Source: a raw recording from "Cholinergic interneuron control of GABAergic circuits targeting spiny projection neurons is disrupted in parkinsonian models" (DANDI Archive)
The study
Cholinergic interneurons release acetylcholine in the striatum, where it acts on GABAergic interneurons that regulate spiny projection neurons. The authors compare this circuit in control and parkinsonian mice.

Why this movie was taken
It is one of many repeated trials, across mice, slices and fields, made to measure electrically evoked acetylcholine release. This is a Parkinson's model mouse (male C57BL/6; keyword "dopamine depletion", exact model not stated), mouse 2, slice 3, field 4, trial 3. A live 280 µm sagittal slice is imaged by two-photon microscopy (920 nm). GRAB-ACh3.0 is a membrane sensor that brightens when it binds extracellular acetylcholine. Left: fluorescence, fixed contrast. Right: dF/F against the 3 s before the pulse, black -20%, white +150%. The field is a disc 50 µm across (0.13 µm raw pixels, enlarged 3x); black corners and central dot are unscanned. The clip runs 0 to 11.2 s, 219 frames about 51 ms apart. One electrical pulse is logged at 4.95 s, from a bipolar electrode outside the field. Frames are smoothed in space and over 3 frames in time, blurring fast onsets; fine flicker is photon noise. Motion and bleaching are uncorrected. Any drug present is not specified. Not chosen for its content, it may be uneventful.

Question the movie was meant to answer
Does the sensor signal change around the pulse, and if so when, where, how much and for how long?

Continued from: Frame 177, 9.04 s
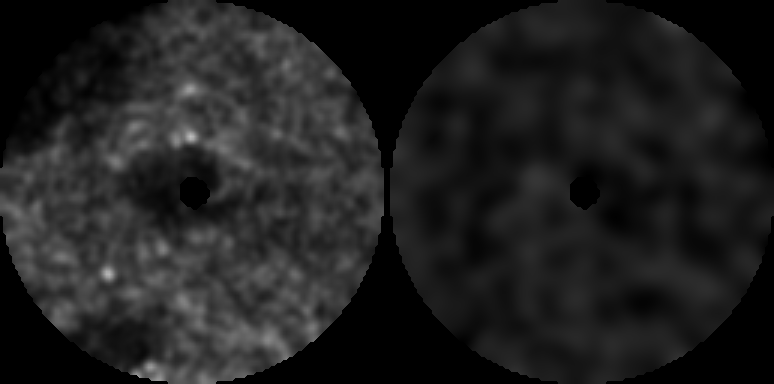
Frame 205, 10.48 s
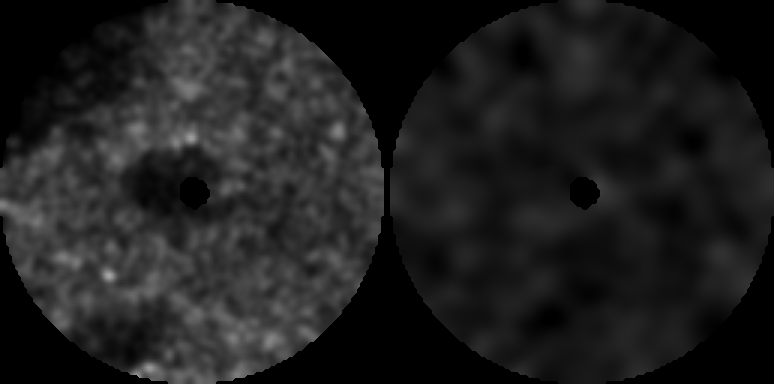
The striatal tissue did not visibly change from 9.04 to 10.48 s, and no second synchronous acetylcholine release appears up to about 5.5 s after the pulse. The neuropil holds about 3-4% below its pre-pulse level, as slow bleaching would leave it, and small dF/F rises and dips, including those beside the unscanned centre at 9.76 and 10.48 s, change place between moments as noise does. The central soma and the compact bright spot in the lower-left neuropil are within about 0.1 µm of their pre-pulse places, so the jump that came with the pulse has almost fully reversed.

The cholinergic axons therefore answered one pulse with one brief, field-wide release, and the sensor recovered within about 1.2 s and stayed there. Clearance and autoreceptors probably help keep the response this short, but no manipulation here tests either. Whether dopamine loss altered its size or duration cannot be judged without control mice, and unsynchronised tonic firing remains invisible to this measure.

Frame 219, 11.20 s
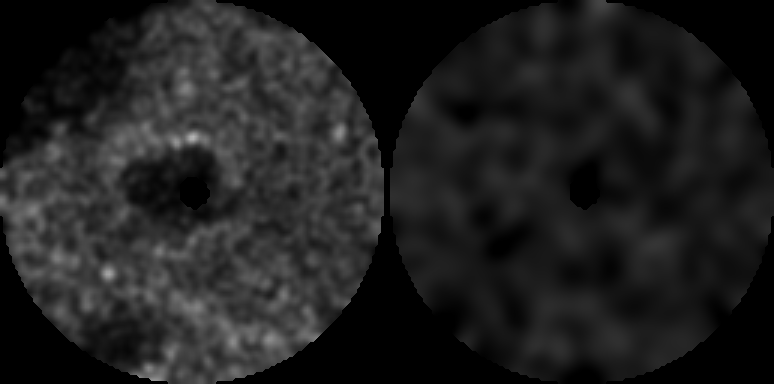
The striatal tissue stays at rest to the end of the clip, 6.25 s after the pulse. The neuropil ends about 4% below its pre-pulse level, in line with the slow decline seen throughout, and no second synchronous acetylcholine release appears. Any lasting change in ambient acetylcholine must therefore be too small to see here, or hidden by that drift.

The one recurring feature is a small below-baseline patch inside the central soma, beside the unscanned centre, present at 10.84 to 11.20 s while the soma's hollow looks slightly darker. Neighbouring membranes do not fall with it, so a real drop in transmitter is unlikely. A slight focus change, or noise where baseline fluorescence is very low, fits better.

Steady structure at the end shows stability, while the evoked release shows only that the cholinergic axons and their terminals still worked.

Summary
In striatum, sparse cholinergic interneurons supply a dense axonal mesh. Their acetylcholine is normally removed quickly by diffusion and acetylcholinesterase, and GRAB-ACh3.0 reports what reaches nearby membranes. From 0 to about 4.8 s, the neuropil stayed near baseline with no visible synchronous release, apart from a slow decline of about 3% that looks like bleaching; unsynchronised tonic firing could be hidden. At 4.88 s, the averaged frame just before the logged pulse, membranes around a sensor-poor hollow, probably a cell body, brightened together. The response reached nearly all neuropil by 4.98 s and peaked at about 4.98-5.03 s. The rim's brief lag probably reflects scan order and averaging. The tissue jumped about 0.6 µm with the pulse and drifted back over several seconds.

From 5.09 s the signal fell everywhere without a travelling front. Inner neuropil reached half its peak by about 5.19 s, a tenth by 5.70 s, and near baseline by 6.17 s. This fits a short, distributed release followed by local acetylcholine removal and sensor unbinding. No second synchronous release, rebound or abrupt field-wide undershoot was evident through 11.20 s; the average slid on to about 4% below its pre-pulse level.

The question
Yes: the sensor signal rises clearly around the pulse. It first shows at 4.88-4.93 s, slightly before the logged 4.95 s because of averaging, and involves nearly all neuropil, while the soma interior and the dark regions respond less. The neuropil averages about 104% dF/F at its peak at 5.03 s, with most sites between about 70 and 130%. It halves within about 0.2 s of peak, with a time constant near 0.3 s, and is essentially over 1.2 s after the pulse (6.17 s); frames to 11.20 s show no lasting change beyond slow drift.

The movie answers presence, extent and approximate duration clearly, but only partly resolves exact onset, local peaks and true acetylcholine lifetime. It cannot show what dopamine loss changed.

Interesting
1. Release looked field-wide, without a travelling front. The early centre and late rim meet at a similar radius in other recordings, controls included, so that lag is most likely scan order and not spread. Many varicosities may have fired together, leaving few neuropil sites unexposed. I am fairly confident of the extent, less so of the source spacing. Fast line scans with labelled cholinergic axons, with and without tetrodotoxin, would test it.

2. A crescent against the central soma exceeded 150% and faded late. The pulse-locked displacement carries neuropil over the dim cell edge there; allowing for it removes about half of the excess at the peak and nearly all of the late residue. Dense cholinergic input to that cell could supply the rest, but my confidence in that is very low. Smaller jumps follow the pulse in other recordings, so every edge bright in dF/F deserves suspicion. Motion-corrected trial averages and a pulse given with release blocked would separate movement from acetylcholine.

3. The decay slowed roughly in proportion to the remaining signal, similarly in rim and inner membranes, without a visible rebound. One shared process, perhaps sensor unbinding after transmitter removal, may dominate: off times of 0.9-3.7 s are quoted for this sensor in slices (PMC9363114), slower than seen here. Yet inhibiting acetylcholinesterase lengthened single-pulse signals in mouse striatal slices without changing their peak (PMC13449880), so clearance matters too. I am moderately sure of the shape, unsure of the cause. The same inhibitor in parkinsonian slices would test clearance; paired pulses with and without a muscarinic autoreceptor antagonist would test suppression of release, provided another sensor is used, because scopolamine blocks this one (PMC10579353).

